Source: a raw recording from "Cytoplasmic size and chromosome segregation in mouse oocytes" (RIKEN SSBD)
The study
The authors artificially halve or double the cytoplasm of mouse oocytes, film them alongside controls, and test whether cytoplasmic size affects the acentrosomal meiotic spindle, chromosome behaviour and the timing of anaphase.

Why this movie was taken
It is one of many recordings made to compare oocytes of different cytoplasmic size; the file name suggests it belongs to Figure 1C. Whether this oocyte is halved, doubled or control was not recorded, nor was its stage at the first frame. Nobody chose it for what it shows. Left: confocal fluorescence, maximum projection of 11 planes 4 µm apart. The archive names no markers: green (EGFP channel) is probably spindle microtubules and magenta (mCherry channel) probably chromosomes, both inferred. Right: transmitted light, middle plane only. 0.119 µm per pixel, field 53 µm. 200 frames, about 4.87 min apart, 0 to 968.8 min; 23 are missing and black. Jumps of the whole field are probably re-centring by the microscope. Images are smoothed, gamma 0.8, with one fixed contrast per channel, so a weak channel may show mostly background; bleaching is uncorrected. The projection hides depth.

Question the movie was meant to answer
How do the green and magenta signals change in shape, arrangement and position over the recording, when do changes occur, and does the chromosome material divide?

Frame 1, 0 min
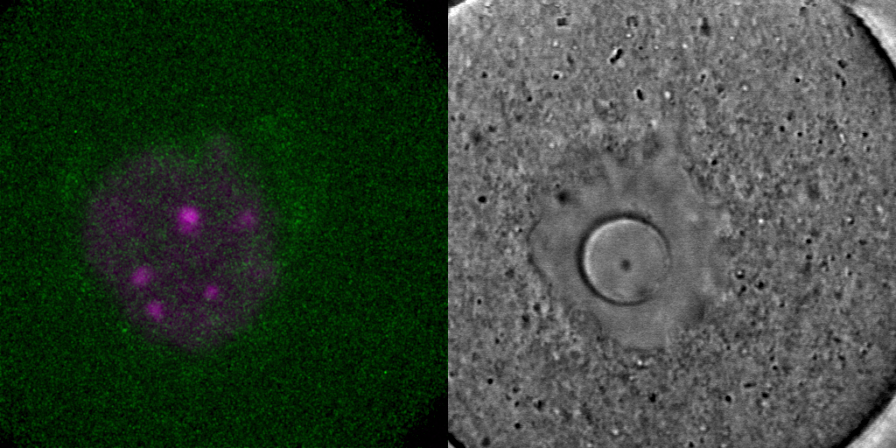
This is a mouse oocyte still in prophase I, with its chromosomes enclosed in an intact-looking nucleus, the germinal vesicle. Transmitted light shows the nucleus as a granule-poor area around a nucleolus about 10 µm wide. The probable chromosome marker is diffuse across the nucleus with about five brighter foci, most beside the nucleolus, which are probably clustered pericentromeric heterochromatin. No chromatin ring encloses the nucleolus, and condensed, separate bivalents are not visible. Scattered foci without a ring resemble the non-surrounded-nucleolus (NSN) state, which in other work matures less reliably than the ringed state (PMC4016838).

The probable microtubule marker is spread through the cytoplasm and weaker in the nucleus, with only faint enrichment nearby and no spindle. The nucleus has a scalloped outline; its envelope may be deforming before breakdown, but one frame cannot show that.

In mouse oocytes generally, falling cAMP lets CDK1 activate, the nuclear envelope breaks down and the chromosomes condense. Without centrioles, microtubules assemble around the chromosomes from many acentriolar organizing centres, become bipolar, align the bivalents and migrate to the cortex. Anaphase I then separates homologs, sending one set into a small polar body.

Cytoplasmic volume could alter this by changing the supply of spindle components or diluting nuclear factors, including those supporting the checkpoint that delays anaphase. The cell edge enters only at the corners, so size alone cannot securely identify this oocyte's treatment.

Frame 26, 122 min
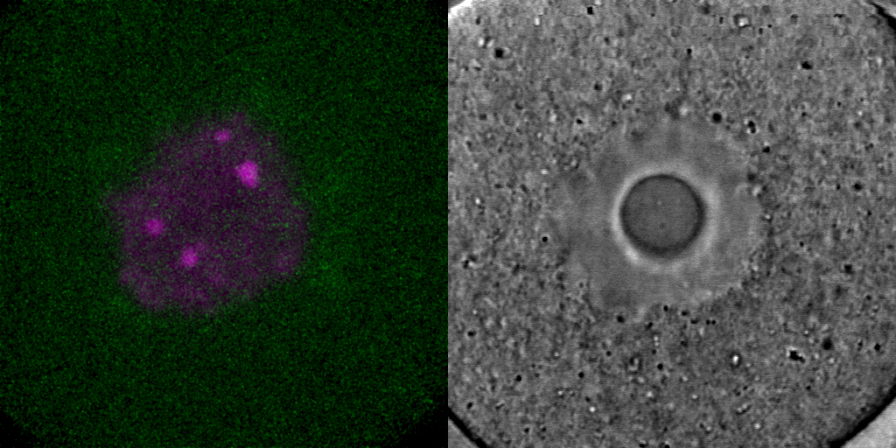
The oocyte remains in prophase I through 122 min: the nuclear envelope still holds the diffuse probable chromosome marker inside and largely keeps the microtubule marker out, and the round nucleolus persists. CDK1 has therefore probably not passed the threshold for envelope breakdown, either because cAMP–PKA inhibition persists or because activation is slow; the frames cannot separate these.

The nucleus is not static. Its lobes and notches form and smooth out repeatedly, so my suggestion that the scalloped outline might herald breakdown is weakened. In mouse oocytes generally, actin-driven cytoplasmic movement and microtubules push on the envelope. Here, weak microtubule-marker patches lie in or beside notches at 39 and 102 min, consistent with local pushing by microtubule organizing centres, but no spindle forms.

The chromatin foci change relative positions without condensing into bivalents, probably through nuclear rotation and jostling; projection hides movement in depth. A small intranucleolar body, clear at 19 and 39 min, is no longer evident by 58 min, perhaps because it left the focal plane.

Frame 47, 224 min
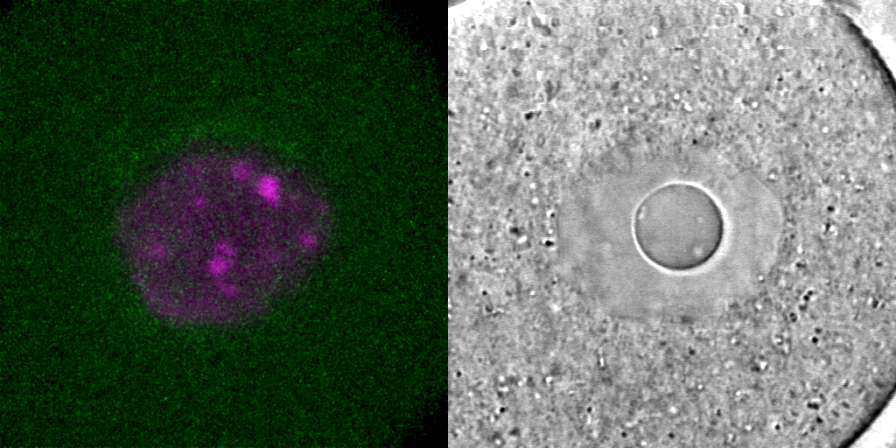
The oocyte is still arrested in prophase I at 224 min, nearly four hours into the recording. The nuclear envelope keeps separating the two probable markers, the nucleolus remains large and round, and no spindle forms. In other work, mouse oocytes freed from inhibitors usually break down the nucleus within one to two hours. Either inhibition persists here, or this oocyte probably activates CDK1 poorly; when any inhibitor was removed is unknown.

The envelope keeps deforming reversibly: a lobe at 190 min and a notch at 204 min give way to a smoother oval by 224 min. The weak microtubule-marker haze beside the nucleus does not consolidate.

About seven chromatin foci are resolved at 224 min, some over the nucleolus. The count has swung between about five and eight since the start, with no trend, so heterochromatin is being jostled and seen from changing angles rather than dispersing. They still form no ring around the nucleolus, and no bivalents appear.

Intranucleolar bodies return when the nucleolus is sharply focused, supporting the earlier focal-plane explanation.

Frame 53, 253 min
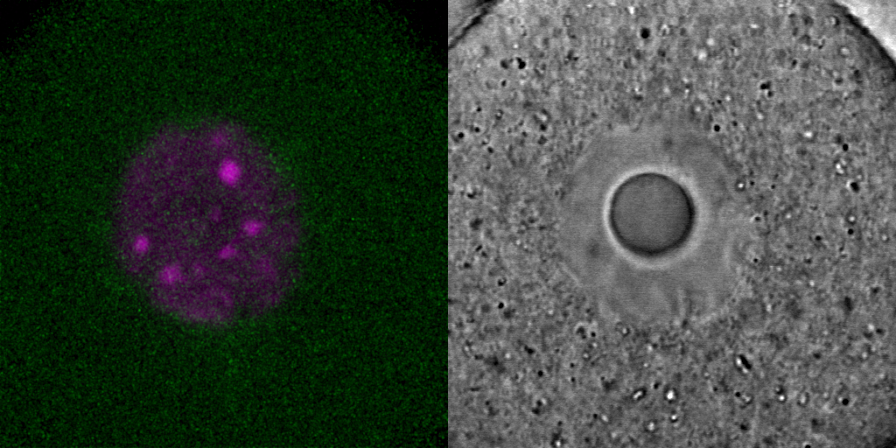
The oocyte is still in prophase I at 253 min: the envelope keeps the probable chromosome marker in and the microtubule marker largely out, the nucleolus persists, and there are no bivalents or spindle.

The envelope remains pliable. It turns angular at 234 min, notches along one flank at 239 min and becomes oval at 243 min, then more compact by 253 min, with fine folds in transmitted light. The area changes little, suggesting reshaping by cytoplasmic forces rather than collapse. The microtubule-marker haze is too faint and transient to identify their source. The chromatin foci still move, and their number fluctuates without a trend.

The cell edge now enters at two corners. Its curvature suggests a diameter near 70 µm, arguing against doubling but not cleanly separating control from halved, and places the nucleus near the cell centre. In other work, actin-driven vesicle movement centres the nucleus (PMC7054987) and probably also shakes its envelope, which would fit here.

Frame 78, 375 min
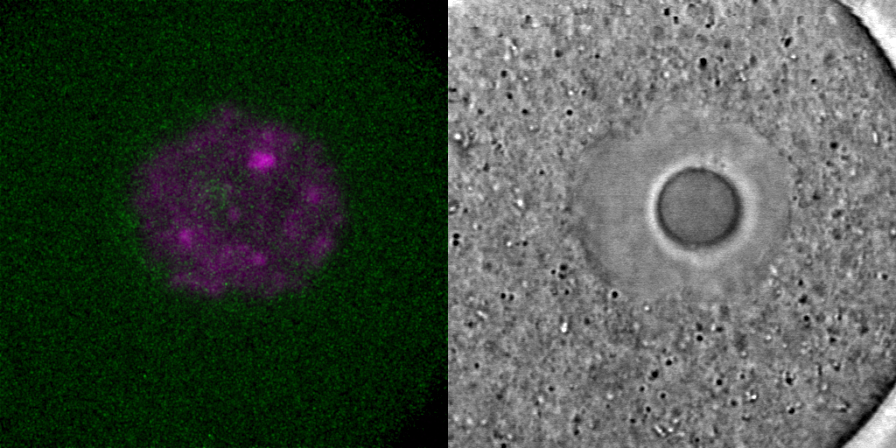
The oocyte remains in prophase I at 375 min, but a patch of microtubule marker has settled against its nucleus. Earlier patches stayed at the nuclear rim. From 336 min one lies inside the projected outline, at 346 min it fills a notch, and through 375 min it stays over the nucleus, up to 8 µm in from the edge and about 1.6–1.9 times as bright as the cytoplasm. It is probably a microtubule-organizing centre pressed into a fold of the envelope above or below the nucleus; the projection cannot show entry, and no spindle forms. In other work, a few such centres sit by the nucleus and dynein stretches them along the envelope before breakdown (PMC4501430).

The nuclear envelope still confines the diffuse probable chromosome marker, the nucleolus keeps its size, and there are no bivalents. So long a delay makes persistent cAMP–PKA inhibition or poor CDK1 activation more likely than a merely slow start, though the movie cannot choose.

The envelope stays pliable: angular and notched at 292 min, elongated at 312 min, broad by 375 min. Its return from each shape supports continual cytoplasmic pushing on an intact nucleus. Several chromatin foci look less distinct at 375 min, which one time point cannot establish as condensation.

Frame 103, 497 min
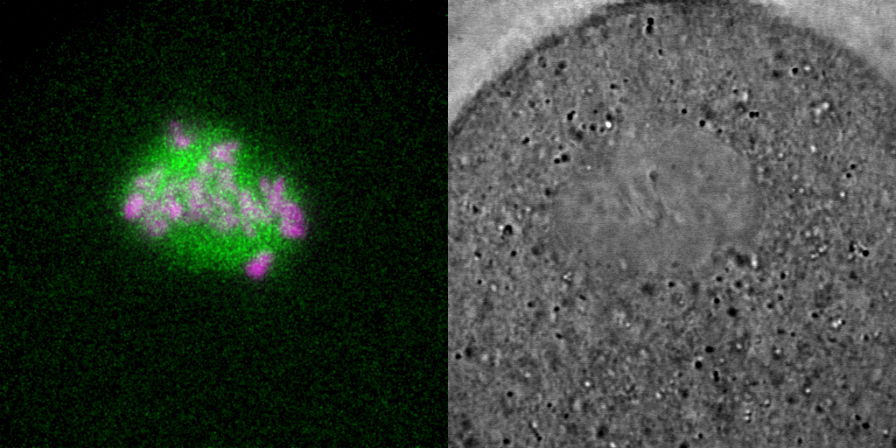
The oocyte has resumed meiosis. By 414–438 min the chromatin foci have dissolved into a finer mesh, probably as condensation begins. At 448 min the chromosomes are thick threads and the diffuse nuclear marker has gone, although a blurred nucleolus and part of the nuclear boundary remain; by 453 min both have vanished and the microtubule marker is no longer kept out. The nuclear envelope therefore gives way between 438 and 453 min. CDK1 has probably crossed its threshold, so the long delay was not a permanent failure.

The microtubule patch stays over the nucleus until 394 min, then sits at its rim until about 428 min. The first new microtubules, at 453–462 min, appear on one flank of the chromosomes, apparently the same side, so that organizing centre may help seed the spindle. By 477 min they fill a ball among compact chromosome bodies, brighter and flatter by 497 min. In other work, chromosome-generated RanGTP and acentriolar organizing centres drive this assembly.

Most chromosomes now form a rough band with microtubules on either side, resembling a prometaphase belt seen side-on. Outliers remain, no focused poles are evident, and nothing has divided. The assembly lies about 23 µm from the nearest cortex, against roughly 26 µm at 438 min.

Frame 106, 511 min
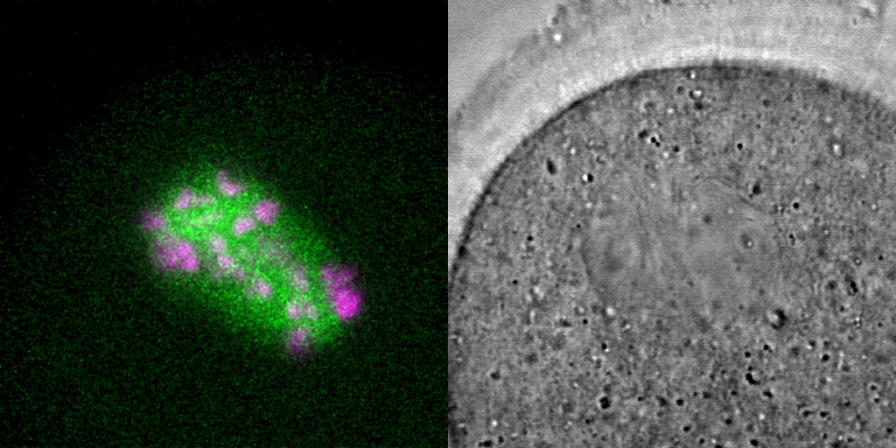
The oocyte is still in early prometaphase. Its microtubule mass stretches from roughly 22 to 28 µm while staying about as wide, and the granule-poor region around it becomes longer too. The chromosomes resolve into more compact, separate bodies, probably bivalents being carried outward as microtubules push among them and chromatin keeps condensing.

The band seen at 497 min opens up: chromosomes now lie along both flanks and at both ends, with a large cluster at one end. That arrangement makes my prometaphase-belt reading premature; a shell of chromosomes on the spindle surface fits better.

In other work, the motor KIF11 slides antiparallel microtubules apart to make the acentriolar ball bipolar. Early sliding could explain this lengthening, but a flattened mass turning in projection could look similar, and neither end has a focused, chromosome-free pole. Chromosomes remaining along the whole length argue against anaphase. The spindle and cell edge shift together, so this is not migration toward the cortex.

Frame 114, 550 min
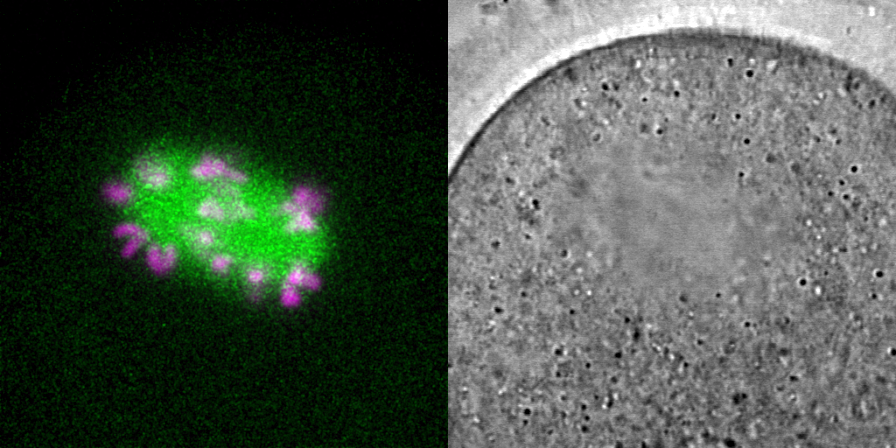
The oocyte is still in early prometaphase, about 90–110 min after envelope breakdown, and is packing more microtubules into its spindle while moving bivalents to the outside. The microtubule signal over the mass rises by about a fifth and fills the core more evenly. The mass, lopsided at 516–531 min, draws in from about 27 to 23 µm by 535–540 min and then lengthens again into a blunt barrel, about 26 µm at 550 min and no wider than at 511 min. The early lengthening was therefore not held; sliding may have been opposed by inward-pulling motors, though tilt in projection could also shorten the mass.

Most chromosomes now rim the barrel, including both ends, where several jut beyond the microtubules, supporting the shell arrangement. Pushing by microtubules on chromosome arms, probably with chromokinesins, could drive this. Several bodies resolve as V or U shapes at 545–550 min, as expected of condensed bivalents whose homologs remain joined by chiasmata.

Neither end forms a focused, chromosome-free pole, and no equatorial belt has appeared. The long axis turns modestly relative to the nearby cortex without clearly approaching it, and nothing has divided.

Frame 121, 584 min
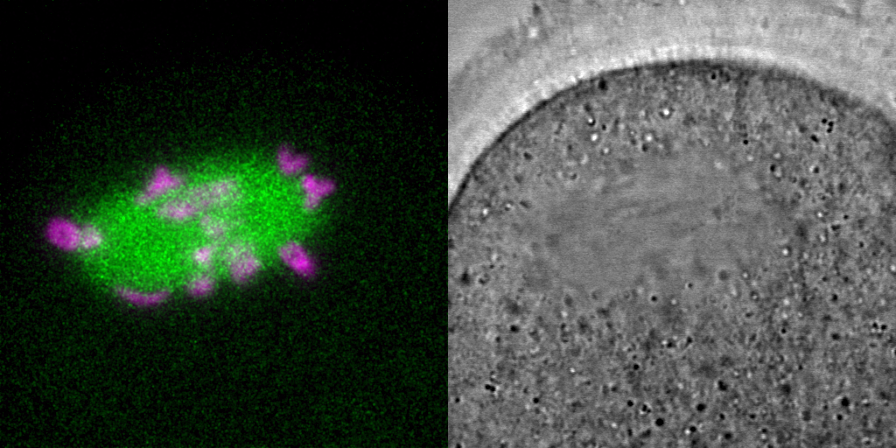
The oocyte is now making its spindle bipolar and starting to gather bivalents midway along it. The microtubule mass lengthens from about 27 µm to 31–33 µm by 565–584 min with little change in width, and fine striations along its axis appear in transmitted light, as expected of aligned microtubule bundles. The renewed lengthening fits KIF11-driven antiparallel sliding, though tilt could still contribute.

From 565 min on, several bivalents near the middle look drawn out along the spindle axis, probably because kinetochore microtubules pull their homologs toward opposite ends. By 574–584 min these bivalents form a loose, oblique central group, with microtubule-rich, largely chromosome-free stretches on either side. Congression is incomplete: bivalents remain at both ends, one well beyond the microtubules, and an arc-shaped one lies along a flank.

The spindle also turns by about 30° relative to the nearest cortex, mostly between 560 and 579 min, ending nearly side-on to it. Meanwhile its centre comes closer, from about 22 to 18 µm from the imaged cell edge. Actin-driven migration may be starting, although depth is hidden.

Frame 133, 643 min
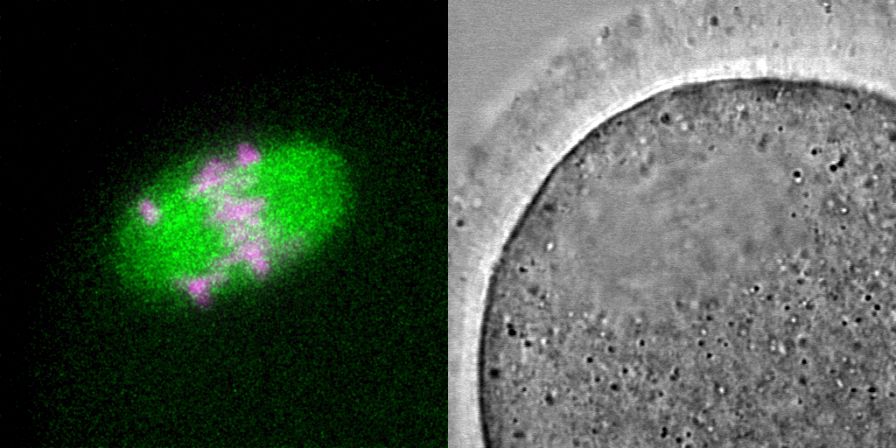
The oocyte is congressing its bivalents, assembling them into a belt across the middle of the now bipolar spindle about 185–205 min after envelope breakdown. At 594 min bivalents still sit at both ends; over the next 40 min most join the centre, several drawn out along the spindle axis, as expected when sister-kinetochore pairs of joined homologs are pulled oppositely. The last stragglers then move fast: a V-shaped bivalent lingers outside one shoulder until 633 min and apparently reaches the belt by 638 min, about 8 µm in one five-minute interval. Between 633 and 643 min the chromosomes' spread along the spindle falls from about 28 to 16 µm. One bivalent still lies toward one pole, and another trails at the belt's edge. In other work, kinesin motors first slide bivalents along microtubules, and stable kinetochore attachments follow.

The spindle holds about 32 µm until 633 min and shortens to 30 µm by 643 min, with blunt poles, as the last large group congresses. Its centre moves steadily nearer the imaged cortex, from about 18 to 14 µm, while the spindle lies side-on to it. This fits slow actin-driven migration, though no actin is labelled. Homologs have not separated.

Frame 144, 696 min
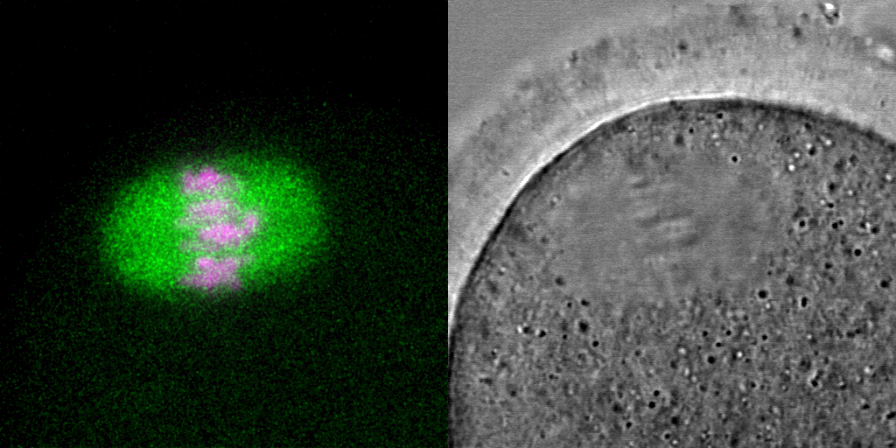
The oocyte has brought its last bivalents into line and reaches a metaphase I-like arrangement about 240–260 min after envelope breakdown. The body trailing at the belt's edge has joined by 652 min, whereas the poleward straggler moves inward more gradually, reaching the belt's margin around 672 min and merging by 696 min. Its passage through the microtubule-rich half-spindle fits kinetochore motors or balanced pulling, though neither is visible.

The plate remains broad and uneven at 677 min, then narrows. Its bivalents look stretched along the spindle axis, matching elongated bodies in transmitted light and suggesting tension on homologs still held by chiasmata. The gaps lie between neighbouring bivalents, not across the plate, so anaphase has not begun; whether the checkpoint is satisfied cannot be seen.

The barrel shortens from 30 to about 27 µm by 652 min and then holds that length, and its axis swings back and forth. Its centre stays 13–14 µm from the nearest imaged cortex, so the approach seen up to 643 min has nearly paused.

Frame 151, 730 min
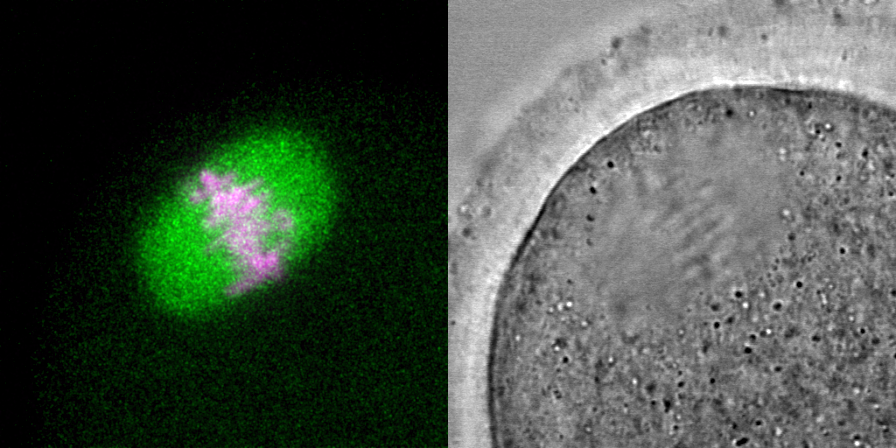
The oocyte holds a metaphase I-like arrangement about 270–290 min after envelope breakdown, while its spindle swings by about 25–30°, mostly by 711 min. Relative to the nearest visible cortex it passes from tilted about 15° one way, through parallel, to about 10° the other way, so neither pole is ever aimed at the cortex. Its centre stays about 13 µm from that cortex, so this is turning without detectable migration. Because the angle to the cortex changes, rolling of the whole oocyte within its zona cannot readily explain it; uneven actin-driven forces on the spindle could.

The bivalents turn with the spindle, as expected of chromosomes held by kinetochore microtubules. The plate is still dynamic: it splays at 711 min, and one bivalent juts toward a pole at 721 min before the belt closes up again. The visible gaps shift as bivalents overlap differently, but no continuous gap splits the plate, and spindle length stays near 27 µm. Homologs therefore appear still joined, presumably because APC/C has not yet triggered cohesin cleavage.

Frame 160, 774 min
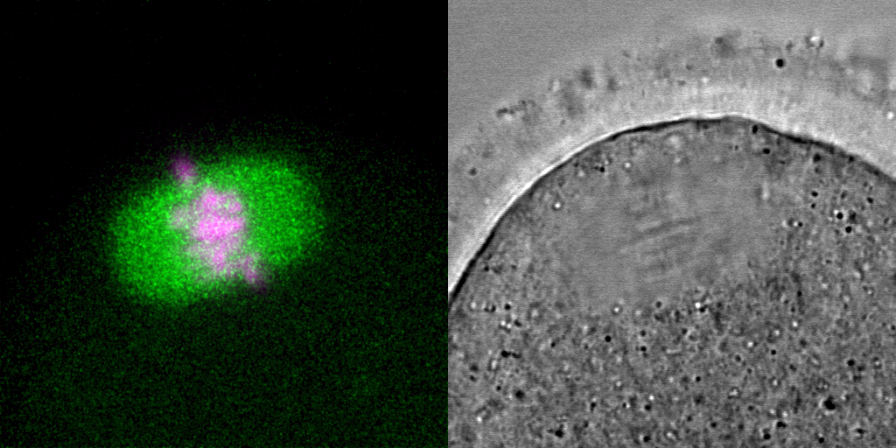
The oocyte remains in metaphase I about 315–335 min after envelope breakdown, but its plate is imperfect: one bivalent moves out of the spindle on the side facing the cortex. It caps the plate at 740 min, juts clear of the microtubules by 750 min and stays there through 774 min, while a second body begins to protrude from the opposite edge. Both stay near the equator, so they are displaced outward rather than toward a pole. Microtubules pushing on chromosome arms while peripheral kinetochore fibres balance poleward pulls could do this; weak attachment is also possible, and fibres too faint to resolve could still hold them.

The remaining bivalents spread at 750–769 min and then gather more tightly, with no lasting split across the plate. The spindle stays about 25–27 µm long, so anaphase has not begun. Its centre is now about 11.5 µm from the nearest cortex instead of 13, a small further step of the approach under way since about 550 min, with the spindle still side-on.

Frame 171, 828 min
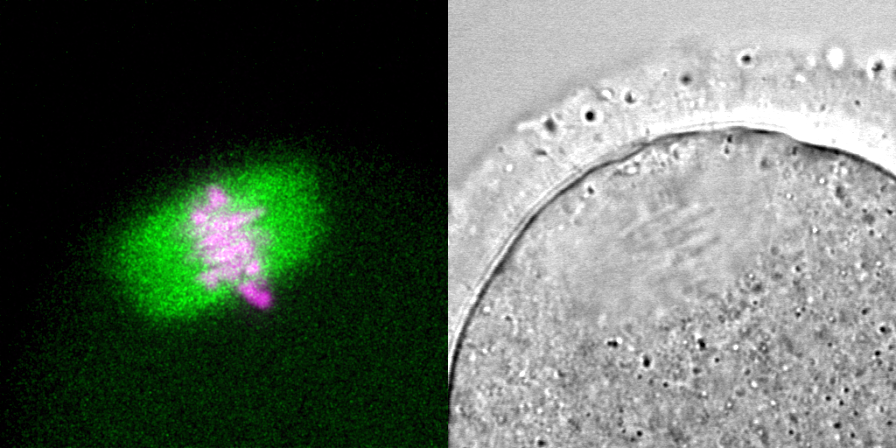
The oocyte is still in metaphase I about 370–390 min after envelope breakdown, correcting one displaced bivalent while another stays out of line. The cortex-facing outlier is back within the microtubules by 794 min and lies close to the plate edge by 808 min, so its excursion was reversible. This favours a bivalent still attached to the spindle or able to reattach, over one permanently lost. The body at the opposite edge stays peripheral and juts just beyond the microtubules by 828 min, yet remains near the equator.

At 794 and 818 min other bivalents resolve as parallel bars along the spindle axis, matched by dark bars in transmitted light. This supports bipolar tension on homologs still held by chiasmata. The gaps separate neighbouring bivalents, not two departing sets.

The spindle tilts slightly but stays about 26–27 µm long and 11–12 µm from the cortex, so its approach has levelled off. In other work, anaphase I starts about 7–9 h after breakdown (PMC6168559), or meiosis I takes about 10 h in all (PMC7054987), so this wait of just over 6 h is not abnormal.

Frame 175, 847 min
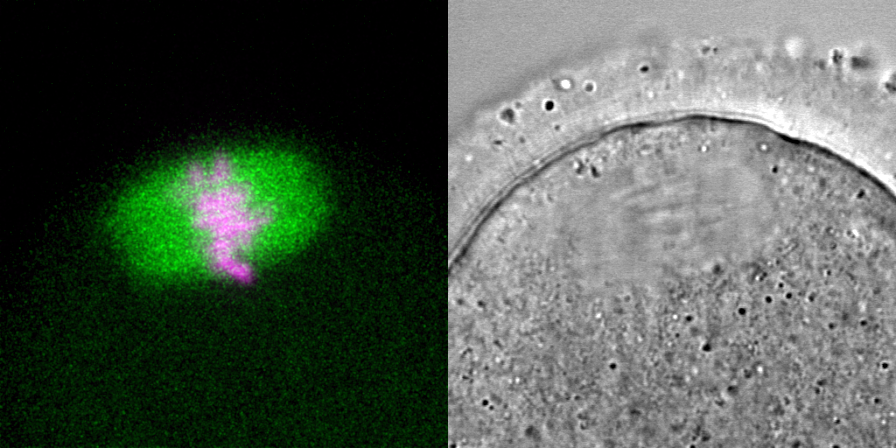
The oocyte remains in metaphase I about 390–410 min after envelope breakdown, and its remaining displaced bivalent is rejoining the plate. At 828 min that bivalent juts beyond the microtubules on the side facing the cell interior. From 832 min it abuts the plate, and by 847 min it forms a bent tail continuous with it, tip still at the spindle margin. Like the cortex-facing outlier earlier, it is probably still held by kinetochore fibres, though overlap in depth could exaggerate the contact.

Other bivalents project briefly toward the poles, and two separate at the cortical edge by 847 min, but no gap crosses the plate and the spindle stays near 26 µm long. Anaphase has not begun.

The spindle shifts about 5 µm sideways relative to the zona and turns roughly 15°, mostly after 837 min. It stays parallel to the cortex and 11–12 µm from it, so this is probably the oocyte rolling inside its zona or the spindle sliding within the cell, not migration toward the cortex.

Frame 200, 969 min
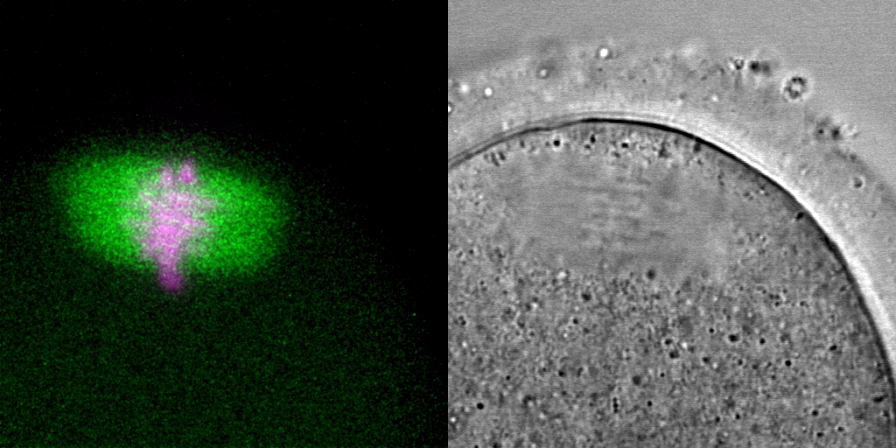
The oocyte ends the recording still in metaphase I, about 510–530 min after envelope breakdown. Its homologs appear joined, and no polar body is visible at the imaged cortex. The plate broadens by 930 min as bivalents extend along the spindle axis, then narrows by 949 min. Parallel bars across the spindle equator in transmitted light support continuing tension on chiasma-linked homologs.

The bivalent facing the cell interior is drawn onto the plate at 852–862 min, but one there leans away again at 881–905 min, is drawn in by 930 min and protrudes from 949–954 min to the end. If these are the same bivalent, it repeatedly rejoins without staying, which suggests imperfect but recoverable attachment.

The spindle stays about 25–27 µm long but thins slightly, from about 16 to 14.5 µm. It remains 10.5–12 µm from the cortex and parallel to it; its turns of 20–30° are matched by shifts round the cell, so the oocyte is probably rolling in its zona. Checkpoint signalling may still restrain APC/C, but this timing also fits an ordinary wait, since in other work anaphase comes about 7–9 h after breakdown (PMC6168559) and meiosis I takes about 10 h (PMC7054987). The recording stops too early to tell delay from arrest.

